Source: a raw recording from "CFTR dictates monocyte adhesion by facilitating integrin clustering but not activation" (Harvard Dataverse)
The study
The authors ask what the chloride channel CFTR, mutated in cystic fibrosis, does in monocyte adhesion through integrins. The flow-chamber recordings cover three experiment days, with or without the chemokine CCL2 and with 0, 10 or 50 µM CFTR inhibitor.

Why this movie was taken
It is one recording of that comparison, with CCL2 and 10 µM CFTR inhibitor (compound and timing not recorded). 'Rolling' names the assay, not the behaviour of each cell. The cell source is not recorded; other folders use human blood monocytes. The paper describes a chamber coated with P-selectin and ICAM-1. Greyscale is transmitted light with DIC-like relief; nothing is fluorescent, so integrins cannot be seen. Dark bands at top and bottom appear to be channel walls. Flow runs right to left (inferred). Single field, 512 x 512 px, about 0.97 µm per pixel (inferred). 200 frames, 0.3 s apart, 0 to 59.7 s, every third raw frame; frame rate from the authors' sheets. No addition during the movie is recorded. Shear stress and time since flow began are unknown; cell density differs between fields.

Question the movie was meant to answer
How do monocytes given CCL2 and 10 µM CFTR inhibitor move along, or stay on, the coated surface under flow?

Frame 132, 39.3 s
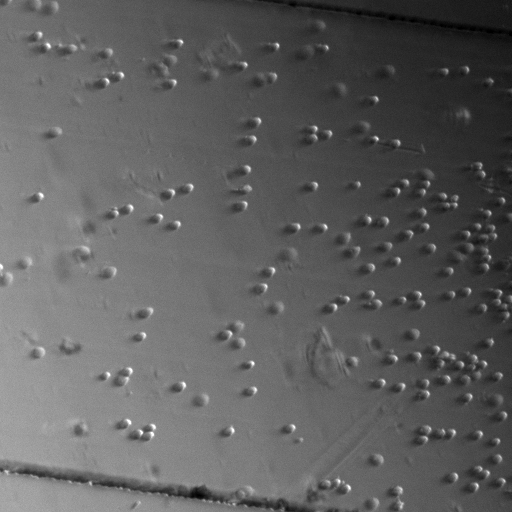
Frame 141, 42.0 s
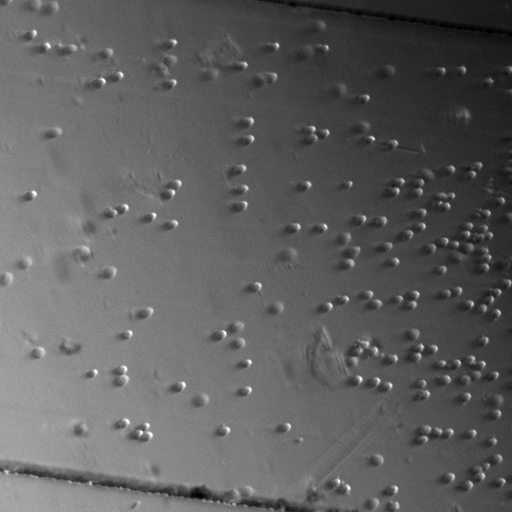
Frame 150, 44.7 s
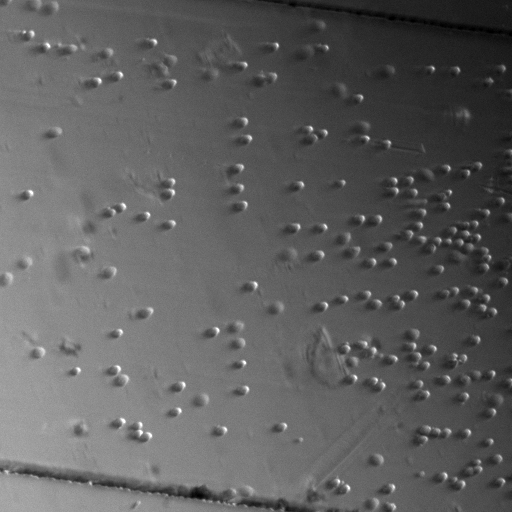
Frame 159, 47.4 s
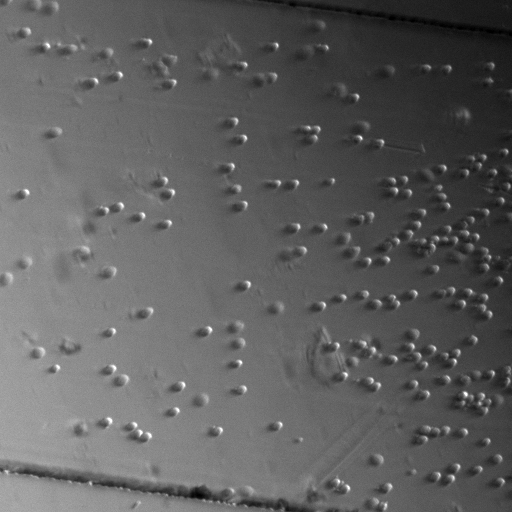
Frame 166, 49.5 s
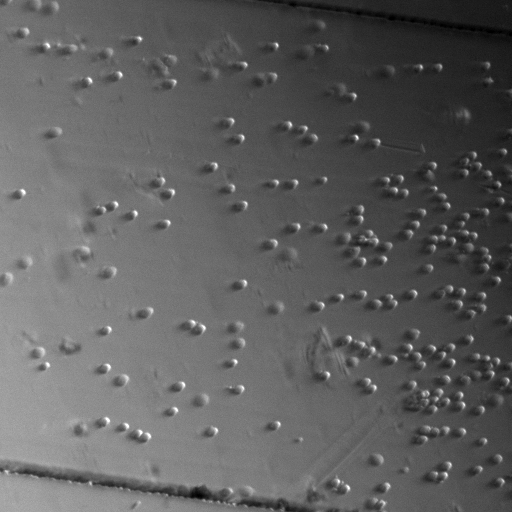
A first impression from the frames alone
Late clumps look granular, with many beads smaller than monocytes, so they may be platelet-monocyte aggregates. In the close-ups, the clump at 39-42 s, the knot at 47-52 s and especially the thin chain at 52.8-54.0 s contain closely packed bright beads that look clearly smaller than neighbouring monocytes. The notes call these mainly monocyte clumps. Established knowledge: activated platelets carry P-selectin and bind PSGL-1 on monocytes. Inference: platelets acting as glue could explain cohesive arrival, stretching into a chain without immediate breakage, and poor lasting grip, because the P-selectin ligands on the monocytes would be partly occupied. Such aggregates would confound counts of recruitment and integrin adhesion.

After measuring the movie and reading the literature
Small beads on monocytes, possibly leftover platelets
Some white blood cells and clumps carry bodies much smaller than the cells, and such bodies were seen in all 6 recordings looked at, with or without drug; leftover platelets are a likely but unstained and unremarkable explanation.

What the claim needs comes first. Calling these platelet aggregates needs a platelet marker, and calling platelets the glue needs a platelet-depleted or EDTA control. Neither can be run on these unstained movies, so identity and mechanism are untested.

What is seen: bodies clearly smaller than monocytes. They are visible in the lower cluster as it arrives, in the chain, and best in a tuft at the edge of the surface flaw, which stays fine-grained over frames 182-200 beside sharp monocytes. Nominal sizes are 3-4 px for the bodies and 8.5 px for monocytes. Similar bodies were seen by eye in 6 of 6 movies, covering vehicle, CCL2 and CCL2 with inhibitor on one experiment day, and on single cells early in this movie. They are therefore not special to late clumps or to this treatment.

Several measurements go against the first reader's wording. Most bright highlights in the clumps are monocyte-width. Narrow ones are 10-17% in five hand-chosen boxes, against 3% in isolated cells and 6% in touching groups, but only 1% in the upper knot, which was one of the named examples. The counts pool frames and were not tested for significance. The clumps look like monocytes with a minority of small bodies.

Residual platelets are the best guess. Comparable preparation in a later paper uses Ficoll, two 300 g washes and negative selection, and Ficoll cells keep platelets through low-speed spins. Blebs, apoptotic bodies and debris remain real alternatives.

Glue and poor grip are not supported. The lower cluster arrives as a unit and splits, but bare monocyte contact would look the same, and clumps were not compared. For isolated cells the speeds conflict: carriers were slower in CCL2 field 2 (0.02 v 1.9 px/s, p=0.014) and tended to be faster in CCL2+inhibitor field 1 (2.09 v 0.78, p=0.095), with no clear difference in the other four; none survives correction for six tests, and carrier groups were as small as 11. The detector also marks shading inside sharp cells, so a real effect could be hidden.

The nearest paper opened found that platelet-leukocyte complexes adhere in a flow chamber and that EDTA lowers the count. What is left is a caution for a purified-cell assay. The source paper could not be opened and its record is silent. CD41 or CD42b staining would settle the identity.

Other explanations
1. Blebs, apoptotic bodies or cell debris, about 30%. For: same size range; free debris in vehicle f1. Against: a tuft of several similar grains is less like single blebs. Not excluded.
2. Defocused or overlapping monocytes as the whole explanation, about 5%. For: most clump highlights are monocyte-width and the upper knot shows no excess of narrow ones. Against: the flaw tuft stays fine beside sharp cells; isolated small bodies in sharper movies. For the upper knot alone this rival stands.
3. Other particles, tethers or membrane fragments, about 5%. For: one of the 4 followed cells has a thin projection rather than a bead.
For clump cohesion: preformed monocyte aggregates, crowding, or platelet bridging are all open.

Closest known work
Nearest opened: PMC6572270 (passages). Heparinised whole blood over TNF-treated endothelium in a parallel-plate chamber; platelet-leukocyte complexes, including platelet-monocyte aggregates, adhered, and EDTA dissociation lowered leukocyte adhesion. Same: such complexes change adhesion counts under flow. Differs: whole blood, endothelium, stained cells; and more, not less, adhesion with platelets. Left as new: only their possible presence in a purified-monocyte P-selectin/ICAM-1 assay, with identity unproven.
PMC8612706 (passages): Ficoll PBMCs after two low-speed depletion spins still carry platelets that bias mitochondrial measures. Same: carry-over confounder. Differs: no adhesion or flow.
PMC13685610 (passages): comparable preparation, no platelet discussion found.
PMC3691142 (abstract): P-selectin on activated platelets binds monocytes; blood flow cytometry.
PMC4859536 (abstract): platelets capture leukocytes in venules; in vivo.

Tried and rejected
Bead load between treatments: cannot be ranked. Isolated cell-views with 2 or more fine peaks were 116/846 (this movie), 136/843 (CCL2+inhibitor f1), 287/595 (vehicle f1), 924/1007 (vehicle f3), 269/414 (CCL2 f2), 293/530 (CCL2 f1), but in sharp movies the overlay marks points on the monocyte's own shaded side, so these are over-counts and not bead-carrier rates. The same false marks could weaken the speed comparison.
Scale-space detection misses beads inside clumps. A width script gave no output and was rewritten (20, 24). A speed run stopped after two movies and was finished at every second frame with slightly different track settings (28, 33). Bead rotation round cells was not measured. The departed chain could not be followed.
Image processing: one raw frame in three is kept, so moving clumps change shape between frames and blur; there is no projection or averaging. 8-bit data, AVI source and 0.97 um pixels limit sizing; relief shading can make false small features inside cells. Excerpting does not explain small bodies that persist over many frames, such as the tuft.

